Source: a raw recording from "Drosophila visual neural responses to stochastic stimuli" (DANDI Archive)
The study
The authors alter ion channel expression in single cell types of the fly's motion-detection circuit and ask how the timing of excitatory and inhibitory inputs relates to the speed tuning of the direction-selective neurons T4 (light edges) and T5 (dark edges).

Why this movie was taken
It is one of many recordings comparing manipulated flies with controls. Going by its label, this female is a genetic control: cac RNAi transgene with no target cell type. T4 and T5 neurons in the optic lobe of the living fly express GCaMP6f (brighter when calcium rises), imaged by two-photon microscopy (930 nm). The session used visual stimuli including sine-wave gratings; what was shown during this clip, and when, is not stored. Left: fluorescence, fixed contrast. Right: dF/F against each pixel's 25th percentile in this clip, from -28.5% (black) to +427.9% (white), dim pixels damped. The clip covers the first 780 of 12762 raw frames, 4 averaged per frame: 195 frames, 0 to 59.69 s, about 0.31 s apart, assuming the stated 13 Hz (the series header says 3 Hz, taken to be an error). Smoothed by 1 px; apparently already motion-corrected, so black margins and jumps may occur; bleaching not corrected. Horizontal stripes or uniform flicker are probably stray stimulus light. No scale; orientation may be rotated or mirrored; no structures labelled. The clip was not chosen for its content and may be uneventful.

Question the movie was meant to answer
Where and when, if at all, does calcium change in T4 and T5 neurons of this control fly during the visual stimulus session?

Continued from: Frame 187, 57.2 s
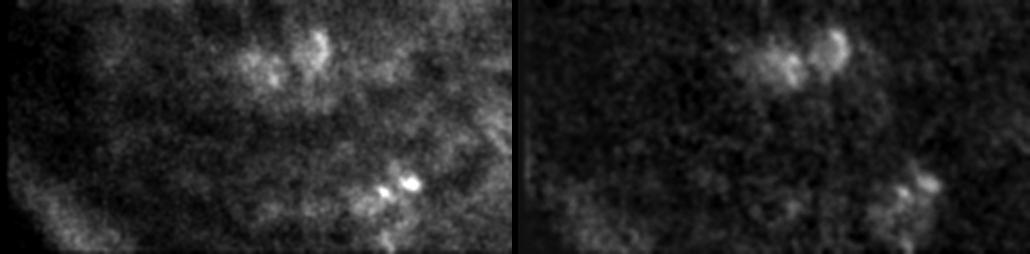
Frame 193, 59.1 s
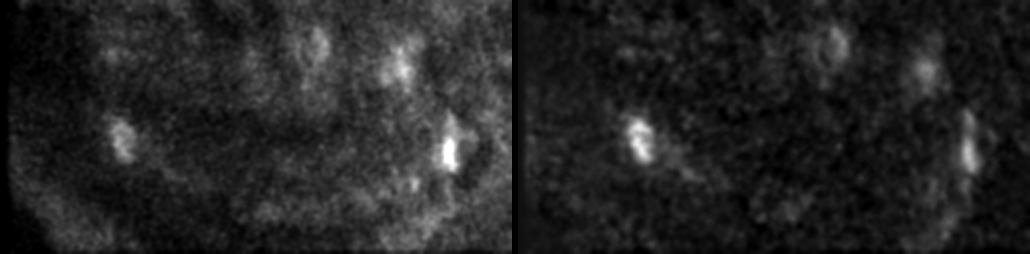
The T4/T5 response is moving between groups rather than rising and falling as one, so drive is reaching different cells in turn. In the upper zone, a third patch starts at 57.5 s, dominates by 58.2 to 58.5 s and fades by 59.1 s. Of the original pair, the one further from it weakens first, while its ring-shaped neighbour lasts longer. This ordered handover fits a stimulus crossing retinotopic columns.

In the lower zone, the knobs dim after 57.8 s as a strip beside the dark border builds in place and stays strong to 59.1 s. At the opposite end, a compact group is at rest at 58.8 s and strongly active at 59.1 s, with a faint oblique process, probably a neurite. The abrupt onset suggests synchronous depolarization, though a focus shift could sharpen it.

This order resembles 9 to 10.5 s, perhaps the start of a similar sweep. Strong episodes come roughly every 12 s, so the 24 s spacing I noted probably marks every second one.

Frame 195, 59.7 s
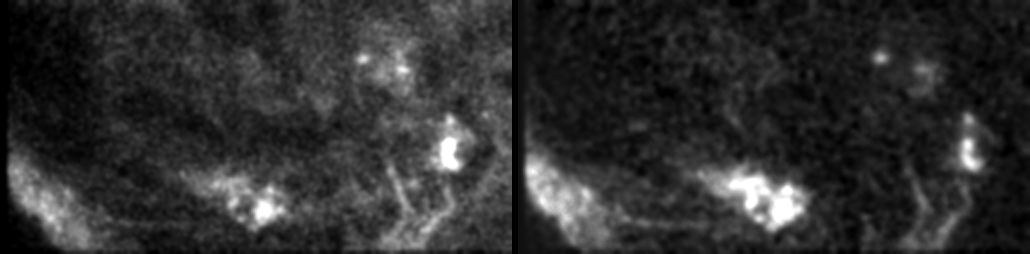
A third wave in this direction is now running along the lower zone, confirming the sweep I suspected at 59.1 s. The compact T4/T5 group active then is only weakly raised by 59.4 s, as a longer strip beside it takes over. By 59.7 s the strip's trailing part has faded, and broader, knobbly processes further along are intensely active. The dark-border cluster stays bright in place, so sideways drift cannot explain the advance. The wave uses the same stratum and direction as those near 11 and 24 s, and opposes those near 34 and 47 s, which ran closer to the darker strip. It repeats the 11 s wave almost step for step after 48.6 s, which strongly suggests that the same stimulus has come round again.

The upper zone does not follow in step: its ring-shaped patch is gone by 59.4 s, another flickers on briefly, and two small foci remain.

The marginal band behind the wave brightens at 59.4 s at the end nearest the wave's start and at least doubles along much of its length by 59.7 s, as it did at 10.8 to 11.1 s. Because this recurs with the wave, it is probably a calcium response rather than a chance focus shift. A thin process extends from the band toward the active group, possibly an axon. Other thin processes reappear as they did at 11.1 s, so they are active neurites or are brought into view by movement tied to the stimulus. The clip ends mid-response.

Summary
T4 and T5 neurons compute motion direction from timed excitation and inhibition in neighbouring columns. Depolarization admits calcium, which GCaMP6f reports. Here the cells alternated between near-rest and five brief episodes: about 8 to 12.6 s, 22 to 25 s, 32 to 35 s, 45.5 to 48 s, and from 56.6 s to the clip's end.

In each episode calcium rose in small groups of processes, then moved through neighbouring groups in the lower zone. This probably reflects a stimulus crossing retinotopic columns. The waves near 11, 24 and 59 s ran toward the dark border in one stratum; those near 34 and 47 s ran away from it, in a parallel stratum closer to the darker strip. The last episode repeats the first, 48.6 s later, almost step for step. Another control fly of this genotype, aligned to the start of its own recording, responds at nearly the same times with the same two wave directions, so a shared stimulus schedule is very likely. Most groups fell quickly, as expected when drive ends, calcium is cleared and GCaMP6f unbinds it, although focus shifts may have exaggerated this. Without a manipulated fly the clip cannot show what the RNAi would change.

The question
Largely answered for where and when. Calcium clearly changes, locally and transiently. Most of the imaged neuropil is near rest at 0.0 s; paired upper patches and lower knobs are active at 32.9 s, a group between the zones at 46.2 s, and a knobbly lower group plus the dark-border cluster at 59.7 s. The 12.3 s frame catches a fading response. Groups switching while others stay in place rule out movement as the sole cause. The marginal band away from the dark border responds too, near 11, 34 and 59.7 s, with waves along it that follow the lower zone; its recurrence, also seen in the other fly, argues against a chance focus shift.

The clip does not show which stimulus caused each response, whether T4 or T5 responded, or which layers these are. Changes of the margin beside the dark border remain uncertain.

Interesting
1. Opposite waves occupy different strata. T4/T5 terminals preferring opposite directions end in adjacent lobula plate layers (PMC5582866), so these strata are probably two such layers, recruited by opposite stimulus directions. The separation is fairly certain, the identity moderately so. Test: align recordings with the stimulus log and map each stratum's direction tuning.

2. The marginal band responds strongly with the waves near 11, 34 and 59 s, in both directions, but hardly with those near 24 and 47 s. Dendrites of different T4 subtypes are highly intermingled (PMC13096777), so the band could be the dendritic layer of T4 or of T5, driven by only one edge polarity, with light and dark edges alternating. This is a guess. Test: light and dark edges, as used elsewhere to sort T4 from T5 sites (PMC10522332), with T4-only and T5-only labelling.

3. A lone lower-zone cluster stayed raised from about 38 to 45 s, between waves. The same site also brightened near 26, 47 to 48.6 and 52 to 56 s, once together with a tissue displacement, so focus drift competes with local drive or spontaneous input; confidence is low. If the header's 3 Hz were right, all times would be about four times longer. Test: record in darkness with a calcium-independent red marker, and verify frame timing.

